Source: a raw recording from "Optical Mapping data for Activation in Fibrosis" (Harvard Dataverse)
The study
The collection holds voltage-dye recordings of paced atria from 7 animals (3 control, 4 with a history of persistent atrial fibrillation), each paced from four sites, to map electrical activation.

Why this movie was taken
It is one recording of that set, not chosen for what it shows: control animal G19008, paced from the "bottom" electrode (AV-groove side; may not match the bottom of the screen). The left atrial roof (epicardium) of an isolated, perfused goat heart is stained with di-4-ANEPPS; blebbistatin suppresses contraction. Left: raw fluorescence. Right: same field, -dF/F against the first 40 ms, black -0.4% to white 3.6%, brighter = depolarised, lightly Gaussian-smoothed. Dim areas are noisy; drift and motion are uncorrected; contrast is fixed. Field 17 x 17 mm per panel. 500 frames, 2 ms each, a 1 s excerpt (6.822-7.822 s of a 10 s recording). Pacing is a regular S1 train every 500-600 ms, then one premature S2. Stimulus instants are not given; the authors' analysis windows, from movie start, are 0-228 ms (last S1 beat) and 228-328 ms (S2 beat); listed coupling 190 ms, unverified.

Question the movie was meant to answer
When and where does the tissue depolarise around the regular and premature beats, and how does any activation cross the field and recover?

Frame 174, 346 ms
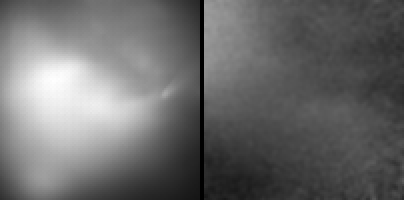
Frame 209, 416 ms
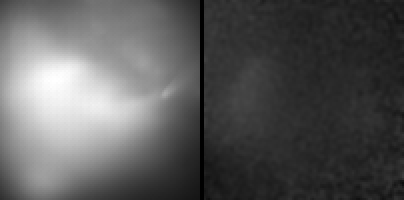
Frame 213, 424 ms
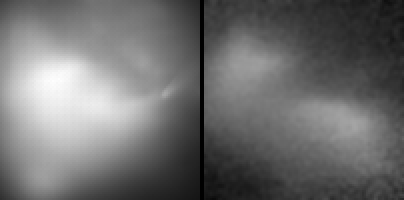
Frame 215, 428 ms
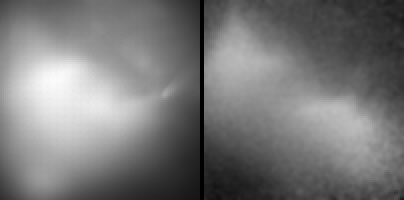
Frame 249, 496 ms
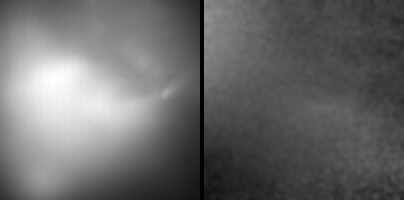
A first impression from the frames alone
The first extra beat surfaces in two distant regions almost together, with tissue between them still near baseline. Seen: a faint patch rises left of centre at 414-416 ms, a second appears toward the lower right by 418 ms, and both are strong by 424 ms with a weaker bridge. The earlier timing notes put the two upstrokes 1-2 ms apart, too close for surface conduction between them at 0.6-0.8 m/s. Inference: one deep bundle may feed two surface exits, or a wave may divide around the field. Caveat: both hot spots lie near edges of the bright raw-fluorescence region and recur in the paced beats, so local optical gain could exaggerate their separation.

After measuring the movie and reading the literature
One extra heartbeat enters the field at two places
In one beat of one isolated goat heart, an extra activation of the left atrium came in from the left edge of the view and 1-3 ms later also appeared separately about 9-10 mm away on the right, too soon to have spread there along the visible surface; the hidden route was not seen.

What cannot be tested comes first: there is no endocardial recording, no stimulus time and no second recording of this animal, so cause and route stay open.

In 1 beat of the 4 in this movie, the first extra beat, activation enters the field at two places. With each pixel scaled to its own amplitude, the left side reaches 50% at 419.8 ms and a right-hand site, B, at 421.2 ms; the saddle between follows at 421.7 and the direct bridge at 423.1. Tissue is later than B in 16 of 16 directions around it, at two distances and two thresholds, every bootstrap bound above zero. The order also holds in the raw panel and after tail correction.

The other three beats act as comparisons. In S1 and S2 the wave starts at B and takes 9-10 ms to reach the left. In the second extra beat it runs left to right in 7.9 ms, and only 3-10 of 16 directions are later than B. Here the lag is 1.4 ms. Surface conduction over 9-10 mm cannot do that (inference from the tissue's own delays).

Could averaging or display have made it? Both panels are smoothed, and both patches are amplitude maxima, which exaggerates their separation. But single fronts simulated on the real amplitude map, with smoothing, blur and noise, never gave more than 9 of 16; a two-source wave gave 16. Depth averaging is real and not modelled, so B's depth is unknown. The 1 s excerpt hides nothing needed for this beat, though it leaves out the run before it.

Measurements against the first reading: the left patch is not an island but the tip of a front from the dim lower-left edge; the bridge is near baseline for only two frames; B leads the saddle by 0.4-1.3 ms, under one frame. A single bundle feeding both sites is therefore not supported. Against my own: the margin is smaller than in the simulated two-source wave, the dim right edge and lower route are poorly resolved, and a bright streak, perhaps a wire, ends 1.7 mm from B, so B may be the pacing contact. B lies within 1.2 mm of where paced beats first appear at 50%, which fits either a fixed exit or that contact.

In other movies, two-site entry is clear in 1 of 5 (G19009, both paced beats). Second minima of 0.5 ms or more occur in 8 of 12 beats, mostly at edges or in poor signal, so that measure alone proves little.

The matched paper does not describe this beat. The nearest opened work, PMC7074567, already shows ectopic atrial beats with endo-epicardial asynchrony and breakthrough. What is new is one modest instance.

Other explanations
1. Optical gain or amplitude pattern: contributes to the patchy look (both spots are amplitude maxima), but normalised times keep both, E2 loses B, and simulated single fronts on the real amplitude map do not enclose B. About 4%.
2. One surface wave from left to B: needs about 7 m/s, and tissue on the way is later than B. About 2%.
3. One broad front from the bottom: tissue below B is 1.6-3 ms later. Dim low route poorly resolved at 20%. About 5%.
4. Second wave entering from the dim right edge rather than from depth: right edge 1.5-1.6 ms later, error +/-0.4 ms, so not excluded. About 20%; still two inputs.
5. Stimulus or wire effect at B, giving fusion with a left beat: a bright streak ends about 1.7 mm from B. Protocol has nothing due at about 415 ms, but stimulus times are not given. About 12%.
6. Two unrelated foci within 2 ms. Less than 3%.
7. Motion or glare: action-potential-shaped and the same in raw and dF/F panels. About 3%.

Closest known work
Nearest, PMC7074567 (opened, passages read): spontaneous atrial extrasystoles in patients increase endo-epicardial asynchrony, with breakthrough patterns as a category. Same: ectopic beats surfacing apart from a surface wave. Differs: human, mostly right atrium, electrodes on both sides.
PMC7047215 (opened, passages read): defines epicardial breakthrough as a wave not traceable to others in the layer, shows a patient example; AF and simulation.
PMC4400155 (opened, passages read): optical upstrokes average millimetres of depth; why a 1 ms margin cannot be assigned a depth. Rabbit ventricle, other dye.
PMC13098657 (opened, passages read): human left atrial posterior wall asynchrony in AF.
PMC11584087, PMC9390318: not opened, abstract openings only.
PMC8496790 (opened): the source, other beats only.
Left as new: only this instance, a control goat left-atrial extra beat with a left front plus a second site where the paced beats surfaced.

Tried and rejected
Isolated left patch: rejected, tip of a front from the lower-left edge. Gain-only, single surface wave and broad bottom front: rejected by normalised times, E2, the ring test and simulation. Minimum-finding as sole test: rejected as unspecific, since light smoothing at 20% gives dim-edge minima of similar size and 8 of 12 other-movie beats pass 0.5 ms. Upstroke width as a depth clue: 8.9 ms at B against 8.8-10.4 in other beats, uninformative at 2 ms sampling. Recovery after S2: B recovers only a few ms earlier (80% at 384 against 386-394 ms), too little to explain the spot. Simulation did not include realistic depth or curved tissue.

